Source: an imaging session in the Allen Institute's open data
# Fast motion turns down most of the inhibitory cells in upper visual cortex

A bold pattern racing across the visual field might be expected to recruit a great deal of cortical inhibition. In the primary visual cortex of this mouse it did the reverse. Stripes drifting slowly excited about a third of the inhibitory neurons. The same stripes drifting eight times faster suppressed 86% of them, at every depth examined. Only 13 of 402 cells were securely excited by fast motion, and most of those lay deep. For the bulk of the population, several minutes of empty grey screen brought more activity than a block of high-contrast gratings.

## The circuit and the experiment

Cortical inhibition comes from several families of interneurons. Parvalbumin cells inhibit the cell bodies of excitatory neurons and tend to follow their summed activity. Somatostatin cells inhibit dendrites, and also most other kinds of interneuron (Pfeffer et al., 2013). VIP cells mainly inhibit somatostatin cells. Layer 1 has its own interneurons, which sit among long-range inputs. Because these families inhibit each other, a stimulus can raise one kind of inhibition while lowering another.

Here the calcium indicator jGCaMP8s was targeted to all inhibitory neurons of a 20-week-old female mouse. Eight planes, each 400 µm wide and between 40 and 322 µm deep, were imaged about 9.5 times a second for 63 minutes. They held 402 usable cell bodies, not counting evident duplicates between planes or cells at the image edge. The two top planes, with 74 cells, are taken to be layer 1. The cells' molecular families are unknown, so every identity suggested below is a guess.

The awake, head-fixed mouse watched gratings drifting in eight directions, with no task on record. Each grating lasted two seconds and was followed by one second of grey. One 14-minute block varied contrast at a drift rate of one cycle per second (1 Hz). The next held contrast at 80% and varied the rate among 1, 2, 4, 8 and 15 Hz, or 25 to 375 degrees per second. Six minutes of grey followed, and then both blocks again, the last of them unlogged but recognisable in the recording.

The files hold no list of trials and no record of running or pupil size. However, a faint flicker, almost certainly stray light from the monitor, reached all planes about equally and gave away each grating's timing and drift rate. It sorted the 280 trials of each variable-rate block into five nearly equal sets, of 51 to 58 trials where 56 were expected. The drift rates below rest on that inference.

Activity is given as ΔF/F, the change in a cell's fluorescence relative to its baseline. A response is the average from 0.5 to 2 seconds into a grating, minus the level just before it. "Slow" means 1 and 2 Hz, and "fast" means 8 and 15 Hz.

## Speed reverses the sign of the population's response

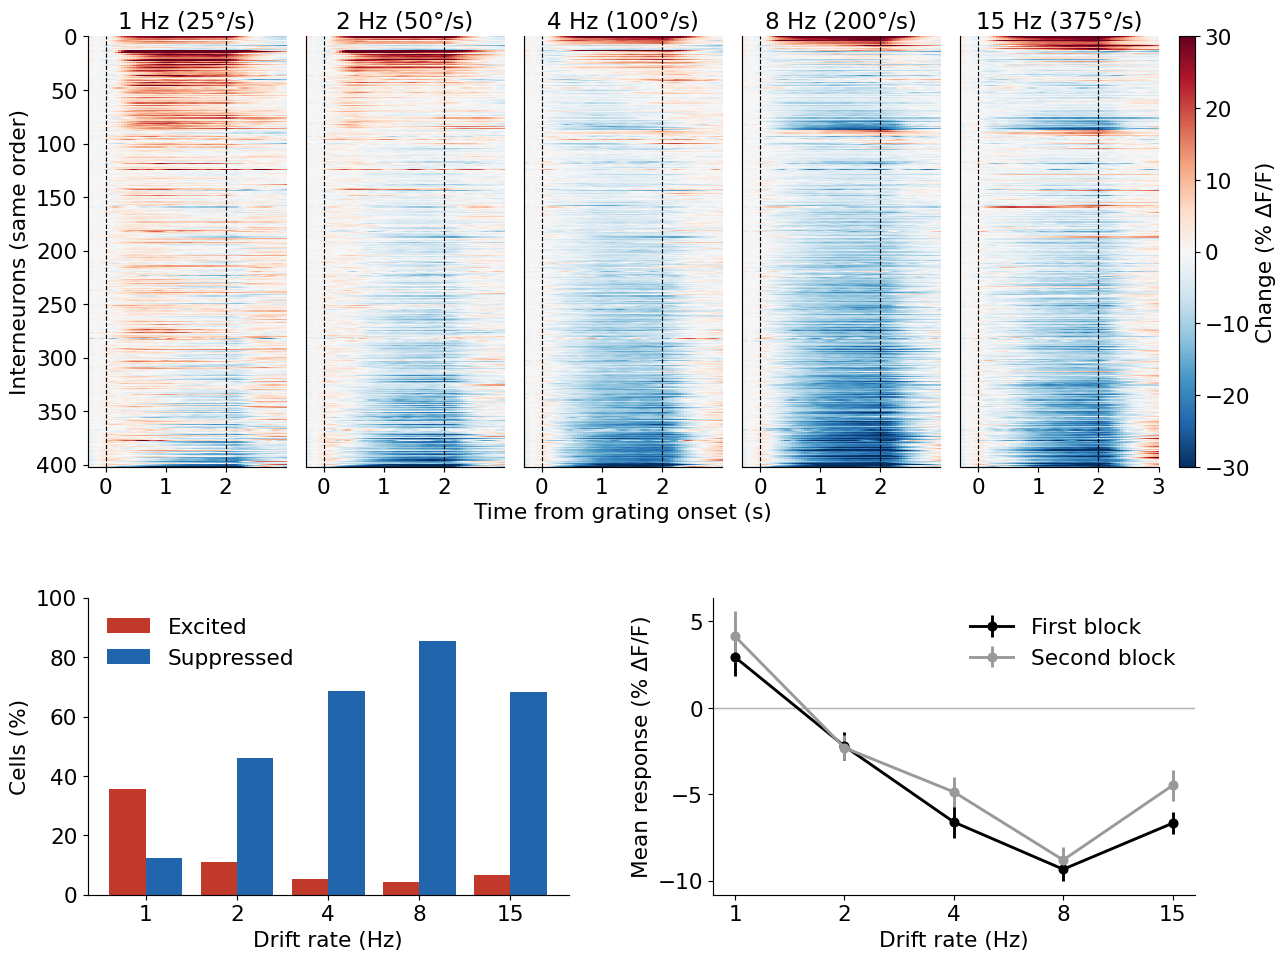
At 1 Hz, 143 cells (36%) were significantly excited and 50 (12%) were suppressed. Doubling the rate was enough to tip the balance. The suppressed share rose to 46% at 2 Hz, 69% at 4 Hz and 86% at 8 Hz, then eased to 68% at 15 Hz. In equivalent stretches of grey screen, only about one cell passed the same test in each direction. The average response went from +3.5% ΔF/F at 1 Hz to −9.1% at 8 Hz.

The suppression was large and dependable. By the end of an 8 Hz grating, the typical suppressed cell had fallen by 12% ΔF/F, or 19% of its own fluorescence once background is discounted. The population fell on 106 of the 112 presentations. Taking both fast rates together, 341 cells were suppressed: 88% of those in layer 1, 91% at 120–146 µm and 80% below 200 µm. Cells kept their individual response sizes between the two blocks, which began 34 minutes apart (correlation 0.90). Response patterns from one block identified the rate of a single grating in the other 58% of the time, against 20% by chance.

The glow of surrounding axons and dendrites, the neuropil, fell too, but it does not explain the result. All 341 cells dimmed with no correction for it, and 289 still dimmed when it was subtracted in full. The drop was also the same size when the mouse appeared to become active, as described below.

Other work gives a different first impression. Bugeon et al. (2022) found that interneurons in these layers were predominantly excited by gratings, with one small family, the Sncg cells, uniformly suppressed. Millman et al. (2020) found that high contrast suppresses many VIP cells. But those studies used rates of 2 Hz and 1 Hz. A suppressed share of 86% is too large to be VIP, Sncg and layer 1 cells alone, and very probably includes parvalbumin cells. One guess at the mechanism is that the local network quietens as a whole, so that most interneurons lose the excitation that normally sustains them.

## Slow gratings excite first, while fast ones suppress from the start

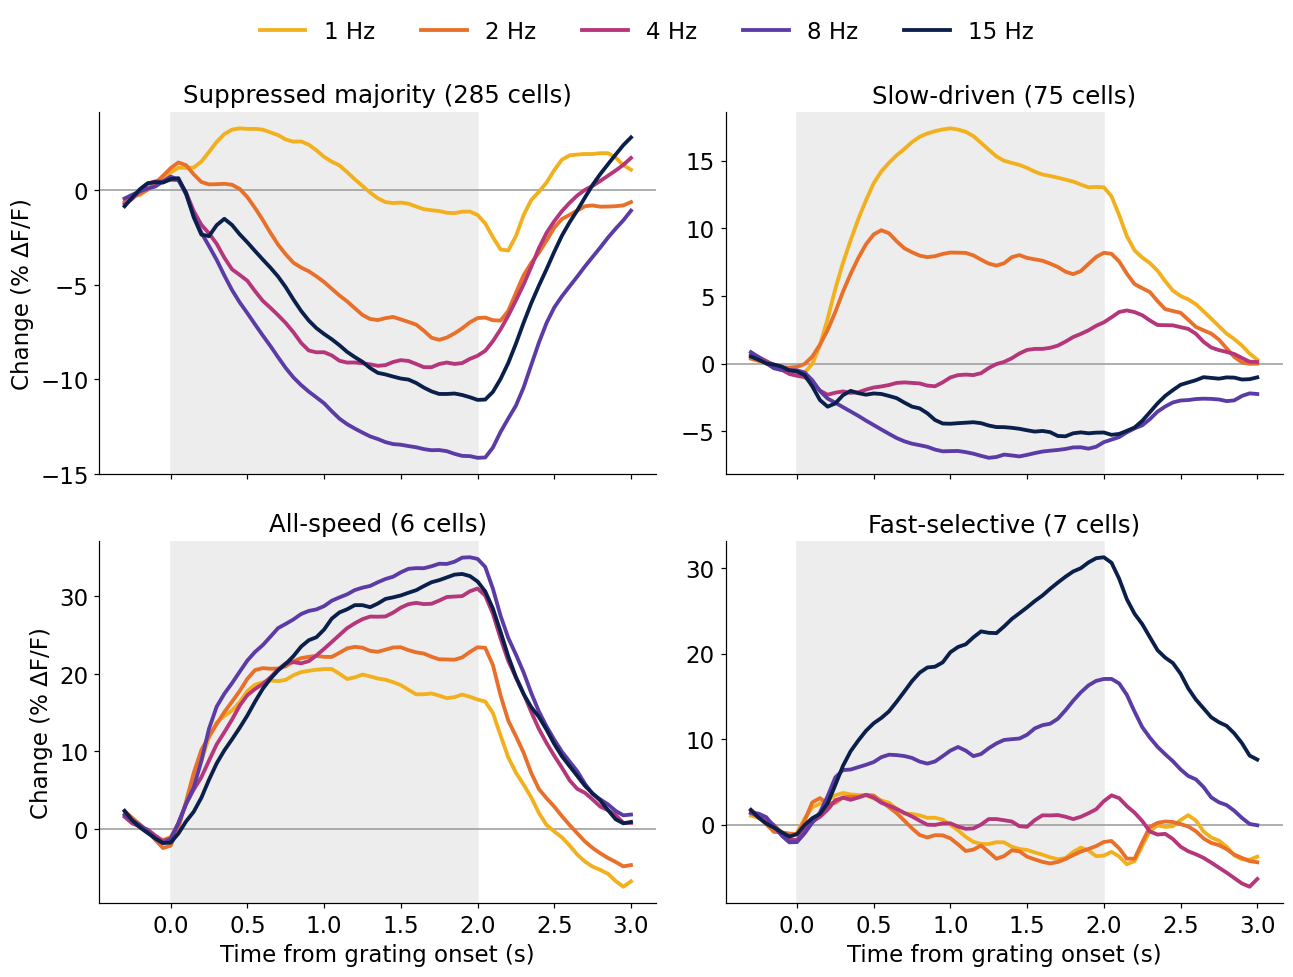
The figure divides the cells by how they responded, leaving out 29 that fit no group. The largest group, the suppressed majority, comprises 285 cells that fast gratings suppressed and that slow gratings, taken together, did not securely excite.

Under fast gratings, the suppressed cells were falling within about 0.15 seconds. None of the 341 showed significant excitation between 0.15 and 0.5 seconds, though a briefer opening burst could have been missed. The typical cell was halfway to its lowest level at 0.69 seconds, a figure lengthened by the time calcium takes to clear. When the grating vanished, cells made half of their recovery during the gap in 0.41 seconds. Both the onset and the recovery are too prompt for darkening by dilated blood vessels to be a likely cause.

At 2 Hz the sign of the population depended on when one looked. In the first half second, 79 cells were excited and 21 suppressed. Over the rest of the grating, 44 were excited and 185 suppressed. Few individual cells reversed. About half of those excited early stayed excited, and fewer than one in ten ended up suppressed. The balance tipped because cells that had barely responded began to fall.

This helps reconcile the session with Bugeon and colleagues, whose 2 Hz gratings lasted only half a second. Stopped at that point, excited cells would have outnumbered suppressed ones here too. Their gratings were also finer and at most 60 degrees wide, and moved at about 13 degrees per second, more slowly than any used here.

A plausible reading is that gratings set off two processes, weighted differently from cell to cell. One is a prompt excitation that favours slow motion. The other is a suppression that arrives sooner and cuts deeper as the rate rises to 8 Hz. Near 2 Hz the first dominates the population briefly and the second wins in the end.

## A fifth of the cells are driven by slow motion

Seventy-five cells (19%) were excited by slow gratings but not by fast ones. They averaged +15% ΔF/F at 1 Hz, +8% at 2 Hz, zero at 4 Hz and −6% at 8 Hz. Sixty-nine of them preferred the slowest rate offered, so their true optimum may be slower still. Fifty-six were significantly suppressed by fast gratings, which means that a single cell could signal speed with both signs. Cells picked this way in one block showed the same reversal in the other.

These slow-driven cells reached half their peak in 0.31 seconds, and most sagged after the first second. They made up a similar share at every depth, 17–21%. Those in layer 1 tended to respond more strongly, with a median of 18% ΔF/F at 1 Hz against 11% deeper down. Two layer 1 cells reached about 85%, although which cells rank highest depends on how the neuropil is subtracted.

Slow-driven cells may pool input from excitatory neurons that themselves prefer slow motion. The group shades into the suppressed majority, which also leaned towards 1 Hz, so it may be one end of a continuum. Many layer 1 interneurons inhibit the top branches of pyramidal cells. If the slow-driven ones do so, they would brake those branches during slow motion and release them during fast motion.

## Thirteen cells run against the rest, in two different ways

Thirteen cells (3%) were excited by fast gratings with or without correction for neuropil. Eleven more qualified only after correction and are not counted. Of the thirteen, eleven lay below 200 µm and none lay in layer 1. All thirteen stayed active to the end of a fast grating. They appeared to fall into two kinds.

Six were all-speed cells, found at 214–322 µm. They answered every rate, with +19% ΔF/F at 1 Hz and a peak of +30% at 8 Hz, the rate at which their neighbours were most suppressed. Their signal kept rising through a fast grating, but only as calcium would accumulate under steady firing. They also acted together. Among gratings of the same rate, their responses rose and fell with a mean correlation of 0.62, against 0.14 for pairs in general. None of 5,000 random sets of six deep cells exceeded 0.44. They lay 50 to 350 µm apart in three planes, so they are not one cell seen repeatedly. Some of their agreement may reflect shared preferences for direction.

The other seven were fast-selective. As a group they changed little up to 4 Hz, then gave +10% ΔF/F at 8 Hz and +22% at 15 Hz. Two of them built up more slowly than calcium accumulation can explain, taking 1.4 and 1.5 seconds to reach half their peak.

Somatostatin cells are the natural guess for the all-speed cells, since they respond strongly to large, high-contrast gratings (Millman et al., 2020). The identity of the fast-selective cells is more open. Excitatory synapses onto somatostatin cells strengthen with repeated use, which would suit the two slow builders. The scarcity of both kinds near the surface raises the possibility that more such cells lie below the deepest plane.

## The excited few are not clearly the cause of the suppression

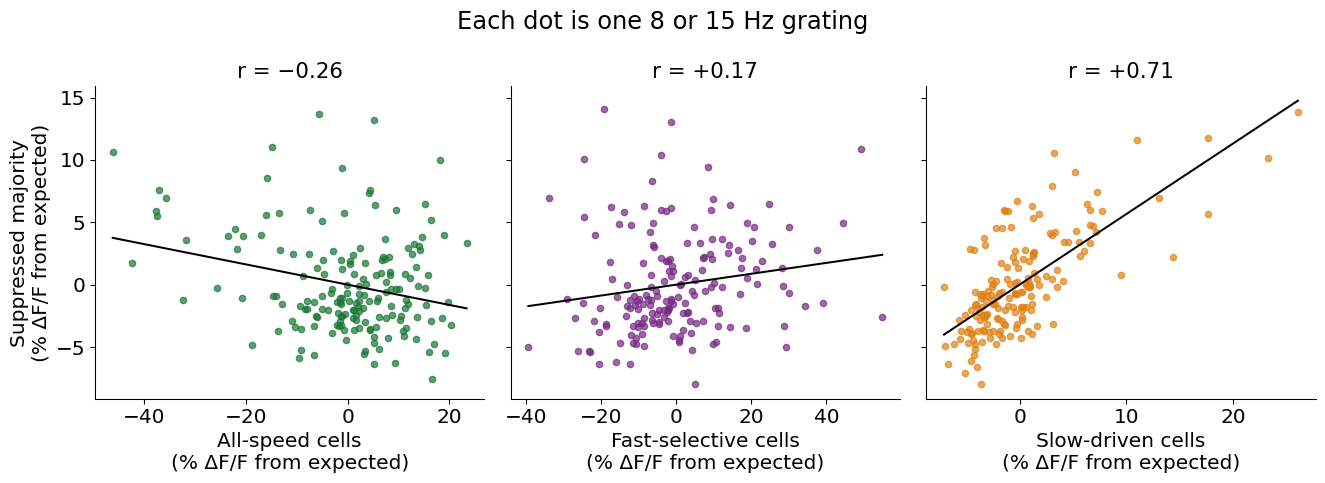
It is tempting to conclude that the thirteen cells silence the rest. If they did, a grating that drove them unusually hard should push the majority unusually low. The figure tests this on 174 fast gratings from quiet periods, after allowing for drift rate and for the activity just before each grating.

The all-speed cells showed the predicted relation, but weakly (correlation −0.26), and it leaned on a few trials in which they barely responded. Its strength is uncertain, because shared neuropil glow masks opposition between cells. It was zero with no correction and −0.44 with the neuropil subtracted in full. The fast-selective cells showed a slight relation of the wrong sign (+0.17). They were also most active at 15 Hz, where suppression had already begun to ease. By contrast, the slow-driven cells moved closely with the majority (+0.71).

There was no opposition in the absence of a stimulus. On the grey screen, second-to-second fluctuations of the majority correlated positively with those of the fast-selective cells (+0.50) and the slow-driven cells (+0.77). Chance was within about ±0.14, and both links survived full subtraction of the neuropil (+0.27 and +0.70). These three groups therefore seem to share a common drive, and it takes a grating to pull them apart. The all-speed cells were nearly silent on grey, and their apparent link to the majority (+0.36) vanished with full subtraction, so it may be only neuropil glow.

The shared drive was modest in any one pair, with a mean correlation of 0.10, but it was widespread. Among the 246 cells with the cleanest signals, it fell only from 0.16 for near neighbours to 0.13 for cells more than 260 µm apart. Pairs that fluctuated together on grey also tended to vary together across repeats of a grating (correlation across pairs 0.46). Similarity of their average responses was a much poorer guide (0.18).

The all-speed cells remain the best local candidates, but correlations can neither prove nor exclude an inhibitory connection. The suppression could equally come from deeper inhibitory cells, or from reduced input to these layers. Large stimuli are known to lower both the excitation and the inhibition that cortical cells receive, an effect reproduced by models of strongly recurrent networks (Obeid and Miller, 2025). Fast motion may push this circuit far in that direction.

## An empty screen releases the majority for minutes

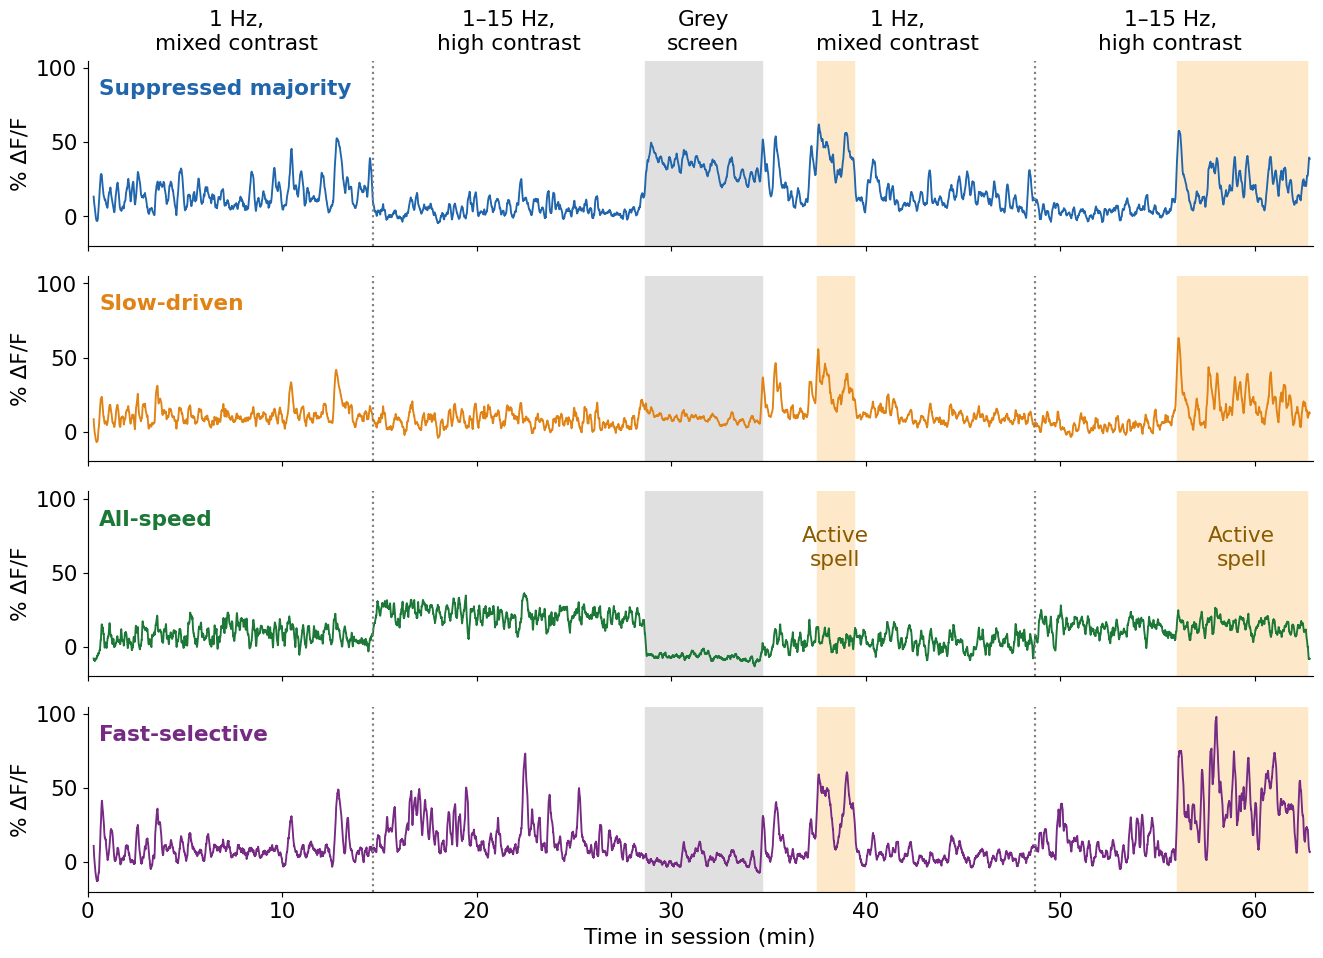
When the first variable-rate block ended, the suppressed majority climbed within seconds to a plateau. These cells averaged 33% ΔF/F on the long grey screen, against 5% over the preceding block. They were still at 27% in the final minute. Across the population, 319 cells (79%) were more active on grey. The all-speed cells did the opposite, dropping from 22% to −7%, while the slow-driven cells hardly changed.

The one-second gaps between gratings were therefore not a true rest. The majority reached only 9% ΔF/F in them before the next grating arrived. The dip during a fast grating is thus more than the decay of a burst triggered by the previous grating's end. It is a further step down in cells that are already held low. Even 1 Hz gratings left 303 cells less active than the long grey screen did, including about half of those that the gratings excited. The slow-driven cells were an exception, averaging 21% ΔF/F during that block's 1 Hz gratings against 10% on grey.

The simplest explanation is that many of these interneurons fire steadily when the scene is uniform, and that repeated gratings hold them down for longer than each grating lasts. One observation argues for caution. In the seconds before the session's first grating, the same cells were quiet, at about −1% ΔF/F. The baseline was still settling then, and what the screen showed is uncertain. The plateau may partly be an after-effect of prolonged stimulation or a change in alertness, and there was only one long grey period in which to see it.

## Active spells lift the baseline but leave the suppression intact

Twice, much of the population rose abruptly for minutes with no change in the stimulus sequence. The first spell lasted about two minutes, and the second filled the last seven. Both came with jolts of the brain that were absent in the 16 minutes between them. The mouse was probably moving or aroused, although this is inferred from the recording itself.

The two spells recruited largely the same cells (correlation 0.81). In both, 182 cells (45%) rose by more than 10% ΔF/F, and only 16 fell by more than 5%. Half of the cells below layer 1 were lifted, compared with 23% of those within it. Cells visible in two planes often changed unequally, so a small shift of focus probably contributes, and the modest decreases deserve little weight.

Fast gratings took as much off this raised activity as before. The 341 suppressed cells fell by 9.2% ΔF/F during the second spell and by 9.7% in quiet periods. Starting higher, they were turned down rather than silenced, to about 12% ΔF/F instead of −1%. The suppression is therefore unlikely to be a by-product of drowsiness.

The spells also separated the two rare kinds of cell, on grounds independent of how they were defined. Six of the seven fast-selective cells were lifted in both spells, and the group's response to fast gratings nearly doubled, from 14% to 26% ΔF/F. None of the six all-speed cells was lifted in both, and their response stayed similar, at 30% when quiet and 26% when active.

Running is known to increase somatostatin cells' responses to large stimuli (Dipoppa et al., 2018), and subtypes within that family differ in whether alertness raises their activity (Bugeon et al., 2022). The two kinds seen here might be two such subtypes, one reporting strong visual stimulation regardless of state and the other combining fast motion with arousal. With six and seven cells, that is only a suggestion.

## What this says about the circuit

In this patch of cortex, the speed of a pattern determined which inhibitory cells were working. After a block of gratings, a uniform screen favoured a large, steadily active majority. Slow motion brought in a fifth of the cells, at every depth. Fast motion turned both groups down and kept a few mostly deep cells strongly active.

This is one session in one mouse, with one stripe width, so speed cannot be separated from flicker rate. Calcium reports firing only indirectly, eye movements were not available, and excitatory neurons were not imaged. The main open question is what those excitatory neurons do during fast motion. They may be freed from much of their local inhibition, or they may fall quiet along with it.

